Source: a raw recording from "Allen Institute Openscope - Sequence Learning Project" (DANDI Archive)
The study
Head-fixed mice on a running wheel passively watch three 2 s natural movie clips (A, B, C) while two-photon microscopy images four visual cortical areas at two depths each. Sessions in random order come before and after training with A-B-C repeated. The collection was made to ask whether cortical neurons come to predict a learned sequence, and whether this is common to several areas.

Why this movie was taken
It is one excerpt of many, not chosen for its content, from the random-order block after 500 A-B-C repeats (one earlier training session), 59 min into the session. Awake male mouse 680787, 101 days old, Cux2-CreERT2;Camk2a-tTA;Ai93: GCaMP6f in upper-layer excitatory neurons, brighter when a cell fires. Primary visual cortex (V1), 263 µm deep. Left: fluorescence; right: same field as dF/F against each pixel's median in this clip, 0% black to +48% white. Flickering speckle is noise. Pixels 1.17 µm; 142 frames over 59.26 s (about 0.42 s each, four raw frames averaged), motion-corrected and smoothed, so fast timing is blurred. Onsets (s): B -1.2, 0.8, 10.8, 30.9, 38.9, 42.9, 48.9, 50.9; A 6.8, 14.8, 20.9, 22.9, 26.9, 34.9, 40.9; C 4.8, 8.8, 12.8, 28.9, 32.9, 56.9, 58.9; grey 2.8, 16.9, 18.9, 24.9, 36.9, 44.9, 46.9, 52.9, 54.9. Running speed 0 throughout.

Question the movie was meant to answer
Which cells, if any, change in brightness, when, and is there any relation to the clip or grey screen shown?

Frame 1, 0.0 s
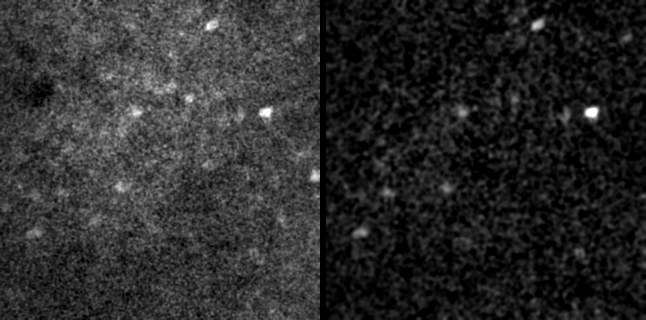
These are excitatory pyramidal neurons of layer 2/3 in mouse V1, set in a haze of GCaMP6f-filled dendrites and axons. When a neuron fires, calcium enters through voltage-gated channels and binds GCaMP6f, whose fluorescence rises quickly and decays over several hundred milliseconds, so brightness reports recent spiking rather than voltage. In other work, each such cell is selective for a few image features and silent most of the time, held there by strong local inhibition. The experiment asks whether 500 repeats of A-B-C leave cells responding to the clips in a way that reflects the learned order; random order can separate clip preference from expectation.

The mouse is stationary and about 1.2 s into clip B. The population is sparsely active: one cell is far above its own median, a second is clearly raised, and a handful, including three in the close-up, are modestly raised, while most of the tissue stays near baseline. A faint ring in the close-up is probably a soma whose nucleus excludes the indicator, and the dark patch in the raw fluorescence is probably a blood vessel. These cells are candidates for B responses, but one frame cannot separate B drive from spontaneous firing or calcium left from earlier spikes; the B repeat at 0.8 s is the first test.

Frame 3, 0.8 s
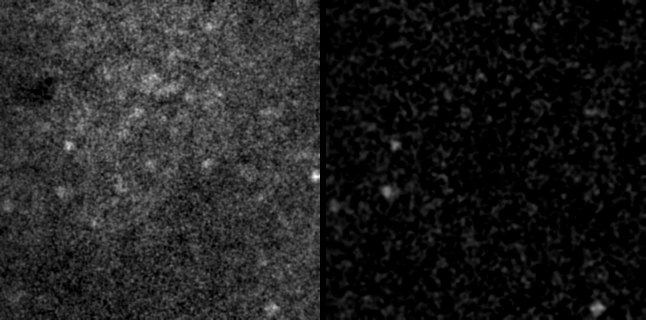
As clip B reaches its end, activity passes from one small set of neurons to another. The most active cell falls to a modest level within about 0.4 s and is near baseline by 0.8 s, and the second, near the upper edge, fades even sooner. That fits brief bursts that stopped, after which pumps and buffers cleared the calcium and GCaMP6f released it. A cell near the lower edge brightens over both steps, a small one on the left appears only at 0.8 s, and its neighbour just below, already raised at 0.0 s, dips and recovers.

This turnover could reflect neurons tuned to different moments of B, or spontaneous firing. The second B is only starting, so the new signals probably belong to the first clip's last moments; the repeat test is still to come. The surrounding neuropil also dims, perhaps from less shared dendritic and axonal activity, though a slight focus shift could contribute. The persistently bright cell at the right edge shows no clear rise above its own median, so its brightness is not evidence of a response.

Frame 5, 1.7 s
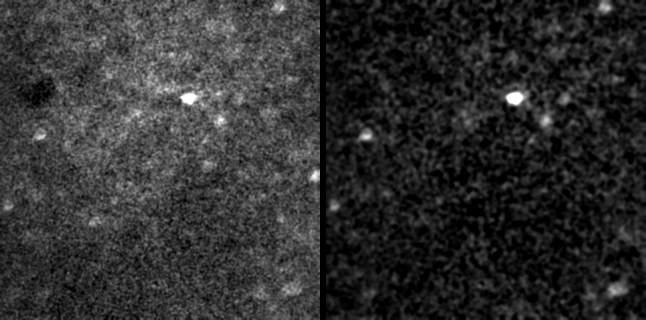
A new set of neurons is recruited as the second clip B runs, while those active at its start fall silent. One cell in the upper middle of the field is barely raised at 1.3 s, then climbs to the top of the dF/F range by 1.7 s, which fits a burst of spikes loading GCaMP6f faster than calcium is cleared. Its neighbour rises over the same two steps, and cells on the left, near the upper edge and near the lower right light up only at the last. The lower-edge cell and the left-hand pair from 0.8 s have faded.

V1 usually responds to a new image within about 100 ms, so this late surge probably follows features later in B rather than its onset. The neuropil brightens too, suggesting broader shared input, or a focus shift. At 0.9 s into B, the clip is just short of the phase seen at 0.0 s, so the next frame gives the closer repeat test; spontaneous firing remains possible.

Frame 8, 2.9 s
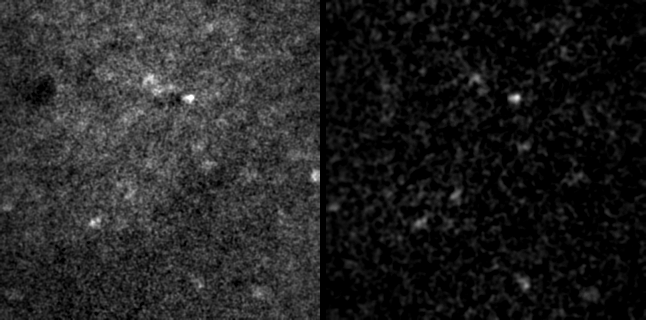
Activity ebbs and keeps changing hands as the second clip B ends. The upper-middle neuron stays at the top of the dF/F range through 2.5 s and is still at about a third above its median at 2.9 s. That probably reflects a burst lasting well past 1.7 s, with calcium clearance only starting. Grey began just 0.1 s ago, so the end of B is a likelier reason for the fall than the blank screen.

Its neighbour and the left-hand cell weaken sooner, while a neuron to its lower left is bright only at 2.1 s, probably after a brief burst. Another in the lower left rises at 2.5 s and stays raised, and weaker cells near the lower edge emerge.

The repeat test, closest at 2.1 s, comes out negative: both of the strongest cells from 0.0 s are near baseline, so their earlier firing was not reliable B drive. Lower-edge activity near both B endings is only suggestive. Background brightness dips, recovers and dips again, weakening the case for sustained shared input.

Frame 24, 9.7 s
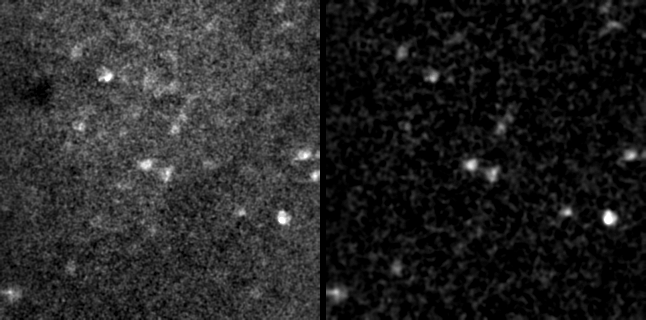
The population goes quiet under grey, then clip A and the second C recruit larger groups. At 4.2 s one left-hand neuron stands out. Early in the first C (5.0 s) only an upper-middle cell and a lower-right cell are clearly raised, and the upper-middle one was equally bright in late grey, so C did not start it. By 0.8 s into A, two neurons along the upper side reach the top of the dF/F range; the one nearest the upper-right corner was already there 0.3 s into A. Both are faint 0.8 s later, as expected after short bursts, and may be tuned to an early feature of A.

A central neuron peaks at 8.0 s, falls to near baseline by 9.2 s and rises again at 9.7 s, which suggests renewed spiking rather than slow calcium clearance. A cell beside the persistently bright right-edge cell surges at the A-to-C switch and stays raised.

The best C candidate is the lower-right neuron: it climbs to about 45% 1.1 s into the first C, rises once more briefly early in A, is near baseline late in A, then is strongly active 0.9 s into the second C. About ten cells are now raised. C after A breaks the trained order, but the same cell also fired in C after grey, which favours C drive over surprise; spontaneous firing remains possible.

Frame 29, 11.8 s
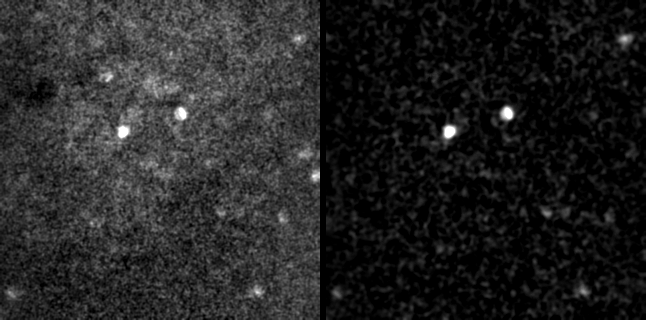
The change from clip C to B is accompanied by a nearly complete exchange of active neurons. The lower-right C candidate drops sharply by 10.1 s and is near baseline at 10.5 s, while the central pair fades more gradually, as expected when spiking stops and calcium is cleared. A neuron in the lower-left corner peaks later in C, at 10.1–10.5 s, so C too may engage different cells at different moments.

In B, an upper-middle neuron goes from moderately raised at 10.9 s to the top of the dF/F range at 11.3 s and stays there. A second, left of centre, is weakly raised at 11.3 s and equally strong at 11.8 s, 1.0 s into B. They recall the pair active at 1.7–2.1 s in the earlier B, but each lies about 15–20 µm from its earlier counterpart, more than a soma's width in steadily registered tissue, so they are neighbours and not the same cells. The earlier pair stays silent here. These are therefore new B candidates without a repeat so far, and B drive, expectation and spontaneous firing remain unseparated; B after C is also out of trained order.

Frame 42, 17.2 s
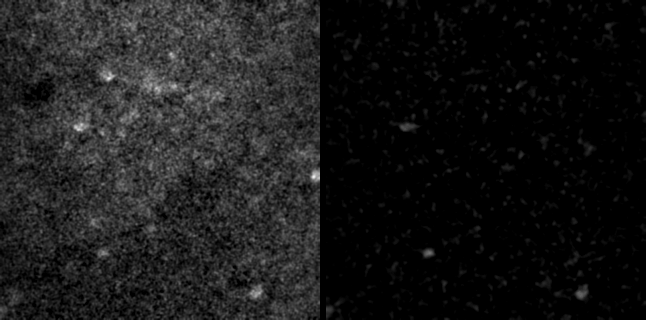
The population passes through B, C and A, this time in the trained order, with different neurons dominating each clip. The pair active in B collapses to faint by 12.6 s, as expected once its burst ends. The upper-middle member is bright again 0.6 s into C, however, so it is not purely B-selective. A neuron at the lower-right edge peaks at the same time and is faint by 14.3 s. Late in C a different pair fires along the upper side, one toward the upper right at 14.3 s and one at the upper edge at 14.7 s, just before A.

A brings the strongest recruitment. Two left-hand neurons, slightly raised in early C, are bright by 15.1–15.6 s together with the neuron nearest the upper-right corner. That corner cell fades within 0.8 s; it lies exactly where one of the two early-A neurons fired in the previous A, so it is now a repeated early-A candidate, whereas the other early-A neuron does not return. The left pair lasts to 16.4 s and is nearly dark at 17.2 s.

Grey is only 0.3 s old, so calcium clearance alone may explain part of that fall. The neuropil also dims, by about 3%, consistent with lost visual drive, yet its decline started during A. Fewer cells are active in this expected C than at 9.7 s, but the clip phases differ.

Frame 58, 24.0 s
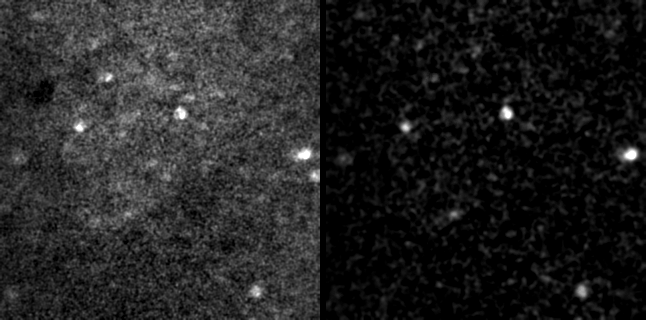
The network falls nearly silent under grey, then a few neurons fire without any clip to drive them. The cells left over from A and the lower-right cell fade by 18.5 s, as their calcium clears. A neuron near the lower-left side is briefly raised at 18.9–19.3 s, fades, and fires more strongly at 20.6 s, joined by one in the lower middle and two weaker cells. The mouse is not running and A is still 0.3 s away, so this is probably spontaneous or internally generated activity, though anticipation cannot be ruled out.

Two A clips then give a close repeat test, and they differ. About 1 s into the first, only an upper-left cell and a lower-middle one are modestly raised. At nearly the same phase of the second, an upper-middle neuron and the neighbour of the bright right-edge cell fire strongly, with the left-hand and lower-right cells also raised. The early-A neuron near the upper-right corner stays silent in both. Recruitment by A is thus variable, whether from internal state or stimulus history. Neuropil at 22.7 s, during A, is as dim as under grey, weakening the idea that its dimming reports lost visual drive.

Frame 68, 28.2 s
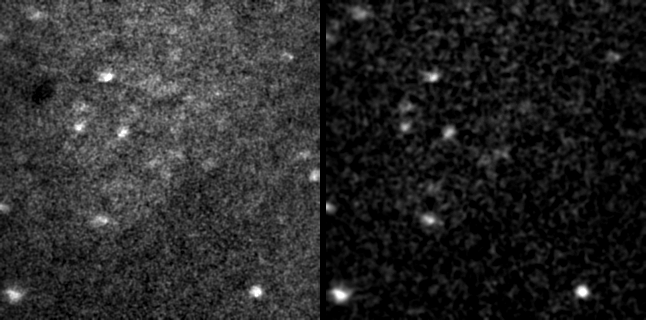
The third A in this run again recruits the left-hand and lower-right neurons, while other members of the active set change. At 28.2 s (1.3 s into A) both are raised, as they were 1.1 s into the previous A, but the upper-middle neuron and the right-edge neighbour are not. This makes the first pair better A candidates, with variability around them. The neuron near the upper-right corner also returns 0.4–0.8 s into this A, the phase at which it fired in the A clips at 6.8 and 14.8 s. The left-of-centre neuron that fired in B at 11.8 s is modestly raised at 28.2 s, so it is not strictly B-specific.

As the previous A ended, a lower-left corner neuron surged by 24.8 s, before grey, so late-A drive is likely, though grey may have prolonged it. An upper-right cell was only faint then and rose mainly after grey began, peaking at 25.6 s, so a grey-onset response is possible for it. Both fade over grey as calcium clears, leaving few active cells at 26.9 s.

The new A brings a brief burst in a central cell at 27.3 s, gone by 28.2 s, and an upper-left one fires at 27.3 s and again at 28.2 s. The corner neuron then climbs again; it is the cell seen late in C, so it is not C-specific.

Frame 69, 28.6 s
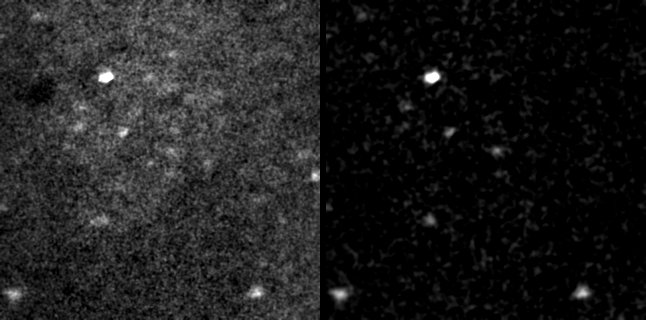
Late in clip A, one neuron fires hard while most of its co-active neighbours fall quiet. The upper-left cell, only modestly raised at 28.2 s, reaches the top of the dF/F range by 28.6 s, which fits a fresh burst of spikes loading GCaMP6f within one 0.4 s frame. C is still 0.3 s away, so late-A drive or spontaneous firing is likelier than a response to C, although anticipation cannot be excluded.

Over the same step the lower-right, lower-left corner and left-hand neurons all dim, and the left-edge cell nearly vanishes, as expected if spiking has slowed and calcium is being cleared. A central cell stays weakly raised. The neuropil dims too, so less shared input, or a slight focus shift, may add to these falls; neither readily explains the strong, isolated rise of one soma. The lower-right neuron's decline before A ends suggests that, if A drives it, it favours an earlier part of the clip.

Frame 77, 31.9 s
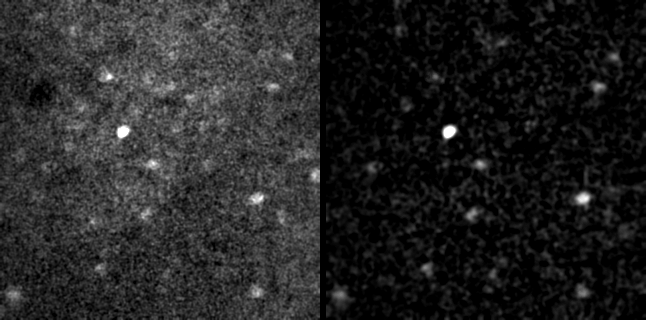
The active set turns over gradually from late A through C, then faster as B recruits a new group. The upper-left neuron stays near the top of the dF/F range to 30.3 s and fades only from 30.7 s, too long for one calcium decay, so it probably kept spiking well into C. A central neuron that brightens at 29.0 s, just 0.1 s into C, was more likely driven late in A.

The lower-left corner neuron strengthens again by 29.8 s, then declines, making mid-to-late C drive plausible alongside its A-related activity. An upper-right cell surges at 30.3 s, 1.4 s into C, and fades over B; it also fired late in the C clips at 8.8 and 12.8 s, so it is a late-C candidate. No lower-right cell is clearly raised at 29.8 s, 0.9 s into C, which weakens the earlier C candidate.

By 31.5 s, 0.6 s into B, a neuron left of centre fires strongly and stays bright, joined by a cell on the right at 31.9 s. The left-of-centre neuron lies exactly where the lower-left member of the pair fired at 11.8 s, at a similar phase of B, which makes it the first clear repeat of a B response. Its upper-middle partner does not return, so the two are not locked together.

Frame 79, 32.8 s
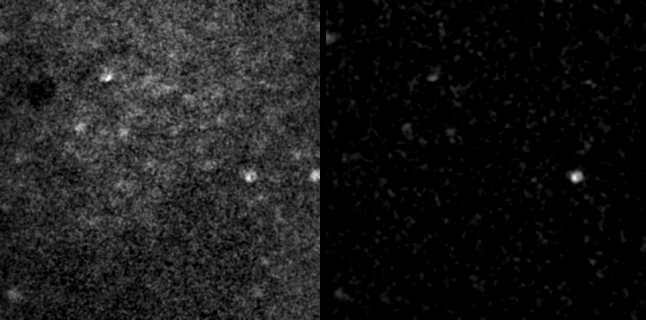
Clip B's early active group shuts down as the clip nears its end, and two other neurons fire briefly in turn. The neuron left of centre is already weaker at 32.4 s, at about 36% above its median, and is faint by 32.8 s, as expected when a burst stops and calcium is cleared. The bright right-hand cell falls faster over the same two steps, and the weaker central and lower cells mostly vanish.

An upper-left neuron, faint at 31.9 s, is strong 1.5 s into B and faint again one frame later, probably a short burst. At 32.8 s a separate soma just above the faded right-hand cell lights up. The same soma was raised from 1.4 s into the B at 10.8 s, so late-B drive is the likelier cause. C is still 0.1 s away, and that earlier B was followed by C too, so anticipation of C, the trained successor, cannot be excluded.

A similar fall of the left-of-centre neuron occurred by 1.8 s into the previous B, suggesting weaker drive late in the clip. The neuropil also dims, so reduced shared input or a focus shift may contribute.

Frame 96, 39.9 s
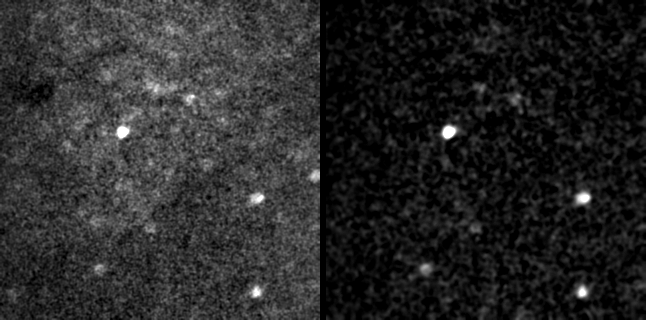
Clip B reactivates the same two neurons as in its previous showing, but the clip C before it shows that the stronger one is not exclusive to B. At 39.9 s, 1.0 s into B, the soma left of centre and one on the right are both near the top of the dF/F range, at the positions active at 31.5–31.9 s. The left-of-centre cell is at baseline throughout grey and reaches the top by 0.6 s into B. Yet it also burst to the top at 34.5 s, 1.6 s into C, then faded early in A, so a feature shared with C or spontaneous firing must be allowed. Its right-hand partner was moderately raised in grey at 37.8–38.2 s, so it is looser still. This B followed grey and the last followed C, so recent order alone does not explain the repeat.

C and A otherwise engaged small, mostly different groups. At 36.1 s, 1.2 s into A, the left-hand and lower-right neurons are again raised with the lower-left corner cell, strengthening the A candidates. The lower-right cell also fires late in grey and through B, however, so it is not A-specific.

Grey again leaves few cells active at 37.4 s, yet an upper-middle neuron reaches the top 0.9 s into grey (37.8 s), holds to 38.7 s and fades as B runs. It is the cell that fired late in the grey before 5.0 s, so a delayed grey response is plausible, although it did not fire clearly in the greys between.

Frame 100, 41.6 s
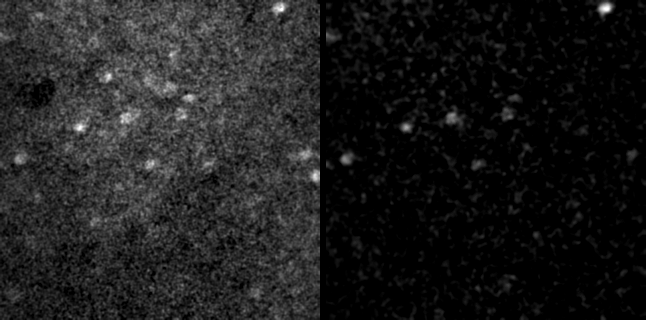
Clip B's active group shuts down again in its second half, and clip A brings up a different, weaker set. The left-of-centre neuron is still strong 1.4 s into B, but its right-hand partner is already dimming; both are weak by 40.8 s and at or near baseline by 41.6 s. That fall begins before A, so it fits drive ending late in B and calcium being cleared, much as in the previous B. Two upper-middle cells are raised clearly only at 40.3 s, probably after brief bursts. One of them also fired strongly 1.4–1.8 s into the B at 10.8 s, so it is a late-B candidate.

By 41.6 s, 0.7 s into A, the neuron near the upper-right corner is strongest. It is the cell that marked early A at 7.1–8.0, 15.6 and 27.3 s, so early-A drive is now well supported. Of the left-hand pair from 15.6 s only one is raised, and it was already up at 40.8 s, so A did not start its rise; the other left-side cells now active are different ones. A central cell is also raised by 41.2 s, as it was early in the A at 26.9 s, but weakens. Neuropil dims during A, so lost visual drive is not required; a focus shift could contribute.

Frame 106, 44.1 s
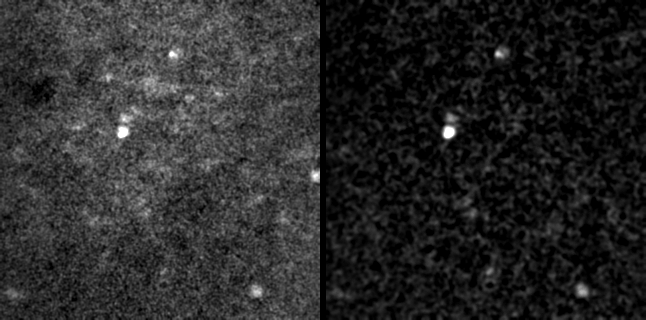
Clip B again recruits a strongly firing neuron left of centre, while A's active group hands over in turn. The neuron near the upper-right corner is nearly silent by 42.0 s, 1.1 s into A, when one left-hand cell strengthens and the lower-right neuron lights up. Both are faint at the A-to-B switch, consistent with slowing spikes and calcium clearance. The lower-right cell's rise supports mid-A drive, but it rebounds 0.8 s into B, so it is not A-specific.

Within B, a cell active since A strengthens by 43.3 s; it is the one that fired briefly at 2.1 s in an earlier B. The soma just below it then jumps from near baseline to the top of the dF/F range at 43.7 s and remains there at 44.1 s, probably through a dense burst. It is the left-of-centre B neuron again, by position and timing, though its right-hand partner is not clearly raised. It has now fired in mid-B after C, grey and A, which favours B drive over sequence expectation, even though its burst in C at 34.5 s shows the link is not exclusive. Neuropil brightens too, suggesting broader input or a focus shift.

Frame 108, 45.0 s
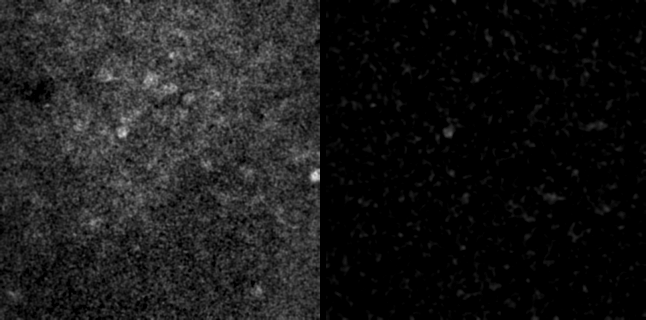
Clip B's active group shuts down late in the clip, as in the other B showings in which it fired, and the network is nearly silent as grey begins. The left-of-centre neuron is at the top of the dF/F range 1.2 s into B, clearly weaker at 1.7 s and faint at 45.0 s. That fits a burst that stopped before the switch, with calcium then cleared over a few hundred milliseconds. Grey is only 0.1 s old, so it cannot have started this fall. Its mid-B firing and late-B decline now recur across four showings, from 10.8 s on, strengthening the case for drive by one segment of B.

The upper-middle cell drops out first, by 44.6 s, while the lower-right cell and the soma just above the B neuron fade more gradually. The neuropil also dims, by about 5% over 0.8 s, but several faint ring-like somata look clearer in the raw fluorescence without a matching dF/F rise, so a slight focus shift may exaggerate the silence.

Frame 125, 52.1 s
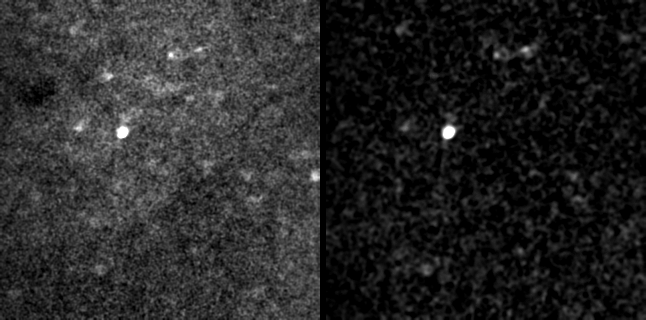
The left-of-centre neuron again fires strongly in both B clips, dropping to near baseline between them, the strongest link between clip and cell so far. It stays quiet in the grey frames, reaches the top of the dF/F range 0.7 s into B (49.6 s), is near baseline as the next B begins, and is at the top again by 52.1 s. It now marks the middle of six successive B showings since 10.8 s, after C, C, grey, A, grey and B. It was silent in the B at 0.8 s and burst once in C at 34.5 s, so drive by a particular B segment is likelier than learned sequence expectation but is not the whole story. The clipped dF/F scale could also hide differences in strength.

Late in the first of these B clips, at 50.4 s, an upper-middle neuron fires briefly, at the same place and phase as late in the B clips at 10.8 and 38.9 s, so B recruits different cells at different moments.

Grey is not silent: another upper-middle neuron fires at 46.2–46.7 s and again from 47.9 s, when the right-edge neighbour also becomes strongly active. Both signals start in grey and weaken during B. It is the cell that fired in grey at 4.6 and 37.8–38.7 s, so a delayed grey response or internal activity is likelier than B drive. The B cell's earlier right-hand partner is not clearly active.

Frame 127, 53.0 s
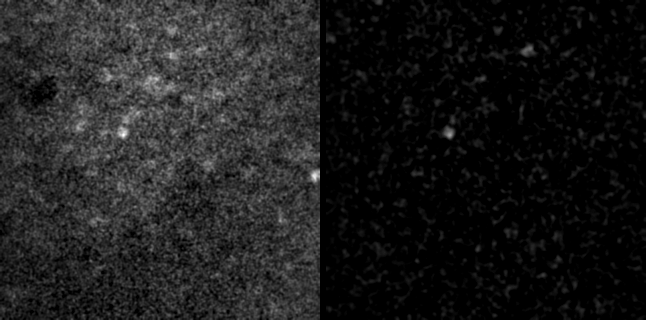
The left-of-centre neuron again stops firing late in clip B, while a second neuron bursts briefly before the clip ends. The B cell is at the top of the dF/F range 1.2 s into B, smaller but still strong at 1.6 s, and only modestly raised at 53.0 s. That fits spiking that slowed before the switch, with calcium then cleared. Grey is just 0.1 s old, so it cannot have started the fall, and the decline closely matches that of the B ending at 44.9 s, supporting drive by one segment of B.

An upper-middle neuron, modestly raised at 52.1 s, reaches the top of the range at 52.5 s and is faint one frame later. It occupies the same place as the cell that fired 1.4–1.8 s into the B clips at 10.8, 38.9 and 48.9 s, so late-B tuning is now likely; it was weak or absent late in other B clips, which leaves its reliability well short of complete. The two neurons thus probably follow successive segments of B. A left-hand cell is also raised at 52.5 s and then lost. The neuropil dims at 53.0 s, so reduced shared input or a focus shift may add to these falls.

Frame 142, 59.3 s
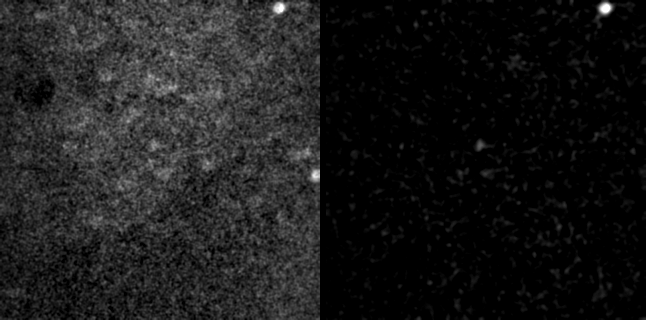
The network fires sparsely through 4 s of grey, goes nearly silent during clip C, then one neuron bursts around the start of the next C. An upper-middle neuron is bright 0.9 s into grey, not evident at 55.1 s and at the top of the dF/F range at 56.3 s, alongside a central cell. It is the same cell that fired in the greys around 4.6, 37.8, 46.2 and 48.8 s, so a grey-related or disinhibited state is plausible, though it missed the greys between 16.9 and 26.9 s. It fades by 57.2 s, 0.3 s into C, as calcium clears, while the central cell stays raised to 57.6 s.

The first C recruits almost no one at 1.1 s, including the lower-right neuron, further weakening that C candidate. The neuron near the upper-right corner, faint at 57.2–57.6 s and lost by 58.0 s, is intensely active 0.4 s into the next C. It was already rising at 58.8 s, just before that C began, and is the cell that marked early A in several earlier showings, so this looks more like spontaneous or late-C firing than an early-C response.

The left-of-centre B neuron stays quiet throughout, in grey and in C. Nothing here isolates sequence prediction.

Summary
Layer 2/3 excitatory neurons in V1 fire sparsely. Each burst admits calcium, GCaMP6f brightens, and the signal fades as calcium is cleared. At most about ten cells were clearly active at once, and the active set usually changed within a second or two. In this mouse line single spikes are often missed (PMC8060029), so quiet means no burst, not no spikes. The strongest cell lies left of centre and fired in mid-B in six successive showings (10.8–52.9 s), fading late in B. It was silent through the B at 0.8 s, burst once as strongly in C (34.5 s) and rose modestly in late A (24.8, 28.2 s). Other cells favoured other moments: an upper-middle one late B, one near the upper-right corner early A, a left-hand one mid-A. Similar-looking pairs in the second and third B were different, neighbouring cells. An upper-left neuron fired from late A through C (28.6–30.7 s). Grey often quietened the network but did not silence it.

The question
Yes for several cells, imperfectly. About 15 of 63 active sites were locked to a clip and moment more tightly than expected (p<0.01), against 0 or 1 when clip labels were shuffled. The left-of-centre cell is strongest at 0.5–1.4 s into B. The late-B cell was strong in four of eight showings (12.6, 40.3, 50.4, 52.5 s), the early-A cell was active in five of seven, and the left-hand mid-A cell in five of seven. None is exclusive: the early-A cell also burst at the last C (59.3 s), starting before it. The lower-right C candidate fired in the first two C clips, then only weakly or not at all. One upper-middle cell fired in six of nine greys (4.6–56.3 s), starting 0.5–1.8 s after onset. The main B cell responded after A, B, C and grey, which favours clip drive, but one short post-training excerpt cannot test learned prediction.

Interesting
1. The main B cell recurs while its partners change: an upper-middle cell at 11.8 s, a right-hand one at 31.9 and 39.9 s, none equally strong at 44.1 s. In other work V1 answers natural movies in sparse episodes at fixed times, with spiking that varies between trials (PMC8397750). I am fairly sure of the variability, not its cause. Test: compare many B trials with pupil size, eye position and receptive fields, which would also address the miss at 0.8 s and the C burst at 34.5 s.

2. The grey-linked cell fires repeatedly without running. It could be a delayed grey response, release from suppression by the clips, spontaneous activity or replay. I am confident it is one cell, less so of the cause, since it missed three greys (16.9–26.9 s). Test: align many grey onsets, and compare long grey periods before and after training.

3. The right-edge cell stays bright throughout with little dF/F change beyond a brief rise at 33.2 s. High indicator expression, raised resting calcium or steady firing could explain this; a median baseline would hide steady firing. I am confident of the brightness, unsure of the cause. Test: check for nuclear filling, image a structural marker, and record electrically from the cell.

